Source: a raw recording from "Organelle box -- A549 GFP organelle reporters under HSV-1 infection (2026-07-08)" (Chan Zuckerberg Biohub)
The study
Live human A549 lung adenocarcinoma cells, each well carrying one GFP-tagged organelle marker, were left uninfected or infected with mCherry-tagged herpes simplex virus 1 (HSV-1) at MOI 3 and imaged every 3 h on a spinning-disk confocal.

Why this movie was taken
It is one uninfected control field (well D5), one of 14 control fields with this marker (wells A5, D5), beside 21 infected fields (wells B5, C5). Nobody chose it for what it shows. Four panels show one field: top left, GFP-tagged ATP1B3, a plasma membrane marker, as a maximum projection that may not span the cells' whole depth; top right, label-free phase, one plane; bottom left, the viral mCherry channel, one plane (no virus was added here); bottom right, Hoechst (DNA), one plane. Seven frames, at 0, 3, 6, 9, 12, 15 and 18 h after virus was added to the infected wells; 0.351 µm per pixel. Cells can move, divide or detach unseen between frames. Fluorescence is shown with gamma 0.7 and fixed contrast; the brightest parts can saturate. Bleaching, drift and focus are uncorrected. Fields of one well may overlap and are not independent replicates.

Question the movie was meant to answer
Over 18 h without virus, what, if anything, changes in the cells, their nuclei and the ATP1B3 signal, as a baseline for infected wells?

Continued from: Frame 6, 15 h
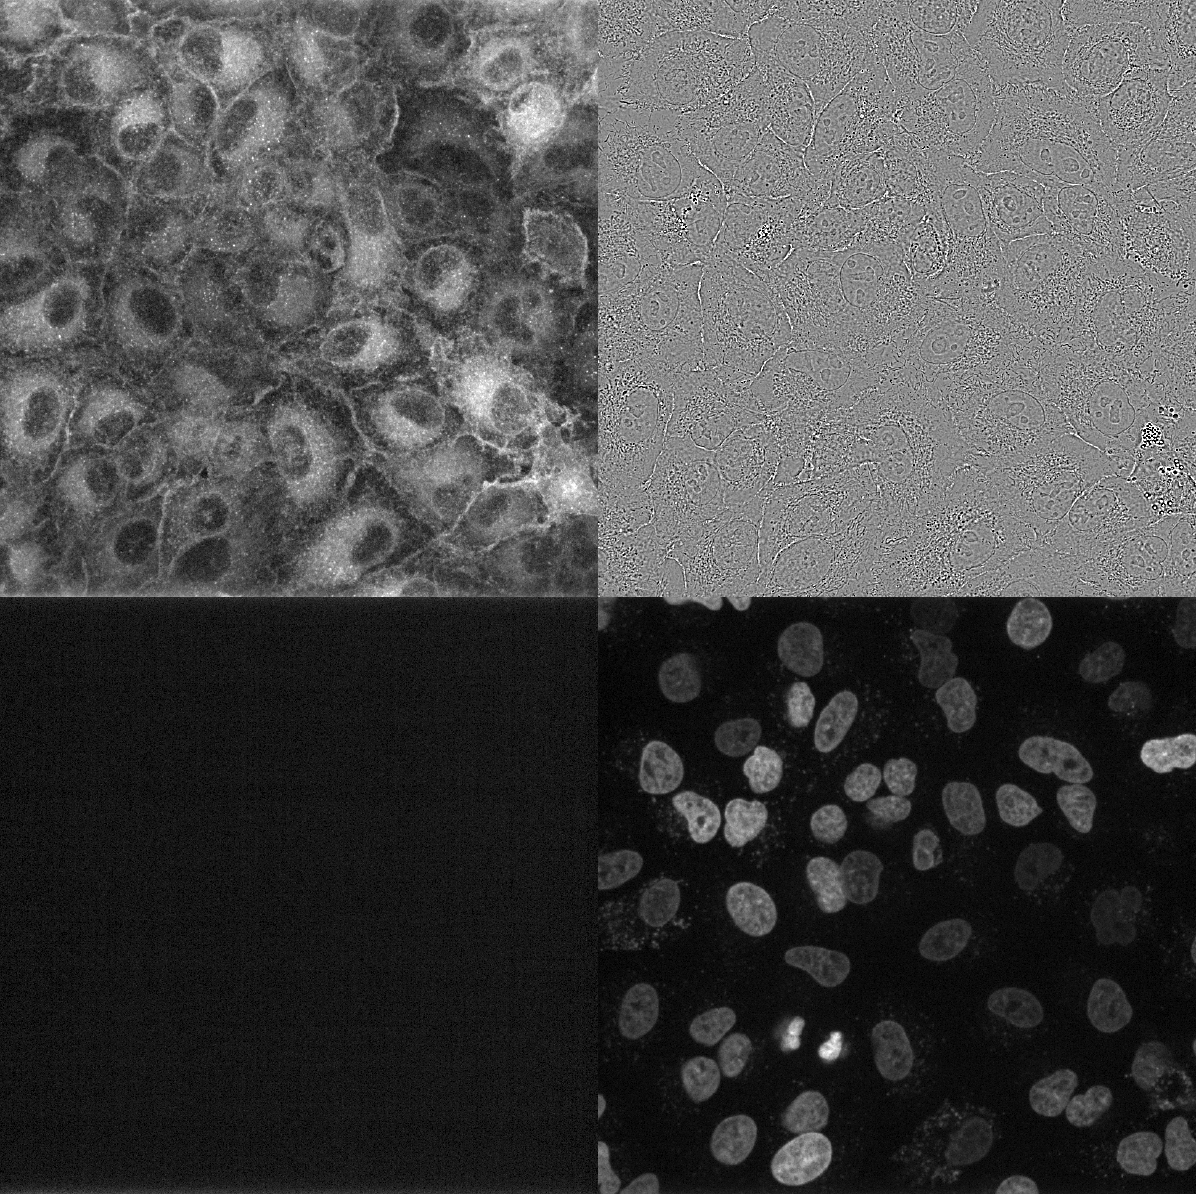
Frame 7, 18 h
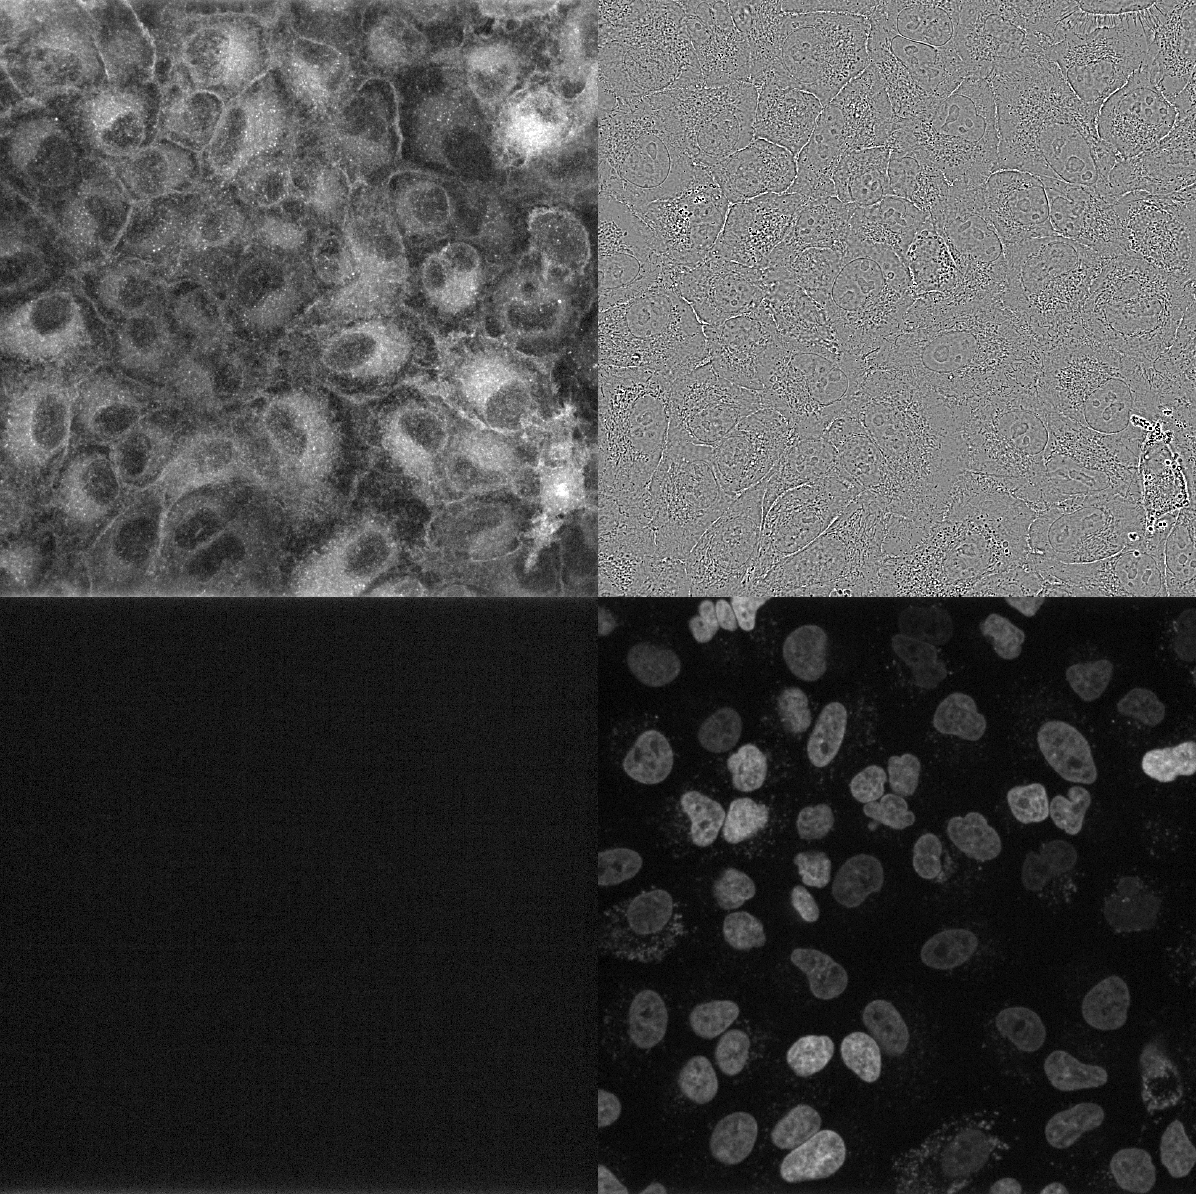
The sheet keeps proliferating, and the division caught at 15 h has now gone from chromosome separation to interphase within 3 h. Its two compact chromosome masses have become smooth oval nuclei, still brighter in Hoechst than most neighbours, as expected while chromatin is still decondensing. Two more single nuclei near the centre have each given way to a smaller pair, probably divisions missed between frames. At the top edge, a cell mostly outside the field has pulled back to a curved margin held by straight retraction fibres, which fits mitotic rounding, though its chromosomes are out of view.

At the lower right edge, the granular cell that has carried cytoplasmic Hoechst puncta since 0 h has pulled in sharply. It is narrow and phase-dense, ATP1B3 marks bright, ragged processes, and its nucleus, a clear oval at 15 h, is now a dim blur beside a ring of those puncta. It is probably dying, though strong retraction alone cannot be excluded, so occasional collapse of an already abnormal cell belongs to this baseline.

The compact, ATP1B3-rich daughter at upper right has spread yet stays bright, so thickness alone seems a weaker explanation than higher expression. The small, phase-dense cell remains attached, and its two-lobed nucleus covers roughly twice its 0 h area, which argues against a dying cell. Dim, irregular nuclei persist, and mCherry stays empty.

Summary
Uninfected A549 cells divided, spread and migrated until an open epithelial sheet became continuous. The Na⁺/K⁺-ATPase maintains sodium and potassium gradients; its β subunit, ATP1B3, marked cell borders, spread surfaces and perinuclear pools that are probably secretory membranes. Gaps took up about 15% of the field at 0 h, 6% at 6 h and 1.5% at 9 h, and had almost gone by 12 h, with ATP1B3 along many new contacts. Pairs of small nuclei implied unseen divisions from 3 h onward. Condensed chromosomes at 9 h and separating chromosomes at 15 h caught mitosis directly; the 15 h pair had become interphase nuclei by 18 h. Visible nuclei rose from about 44 to about 65, though migration across the field edge contributes. One small, phase-dense cell with a two-lobed nucleus persisted, and its nucleus grew. Another cell, carrying phase-dense granules and cytoplasmic Hoechst puncta from 0 h, collapsed by 18 h and was probably dying.

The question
This movie answers the question clearly for sheet behaviour and partly for ATP1B3 and death. Without virus, cells close gaps (0–12 h), crowd together, round up and condense chromatin in mitosis (9, 15 h), and form smaller daughter nuclei. Lobed or dim nuclei exist from 0 h, and collapse can occur (18 h). ATP1B3 remains at many borders but varies among cells and in perinuclear prominence; its mean cellular signal fell by about 16% by 6 h and then held steady. The mCherry channel shows no cellular signal throughout. Uncorrected focus and bleaching prevent firm conclusions about intensity or trafficking, and 3 h gaps hide events. One field cannot set rates for infected wells.

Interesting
1. Hoechst puncta outside nuclei become several times denser, mostly from 6 h on, clearest around some dim nuclei. They rise roughly two- to fivefold in the three other control fields checked, so virus is not needed. Lysosomal dye, mitochondrial DNA, ingested DNA or mycoplasma could explain them; their identity is unknown. Lysosome and mitochondrial nucleoid markers, plus mycoplasma testing, would help. ABCG2 inhibition could test whether dye efflux contributes to dim nuclei.

2. The dim, multilobed nucleus right of centre persists through 15 h and looks rounder at 18 h, without visible division. It may reflect earlier faulty mitosis, with arrest possible. Persistence is fairly certain; cause and arrest are not. Frequent tracking, lamin staining, DNA content and EdU would test this.

3. Nuclear Hoechst fades by about 40% over 18 h here and by 40–50% in the three other control fields, even in a large nucleus that never divides. Bleaching, dye loss or redistribution, dilution by division and focus could all contribute. Fading alone is therefore not a sign of infection, although one infected field checked faded further, by about 70%. ATP1B3 border signal relative to the perinuclear pool shows no lasting fall, so crowding has no clear effect on pump placement. Unilluminated control wells and fixed DNA staining would separate the causes of fading.

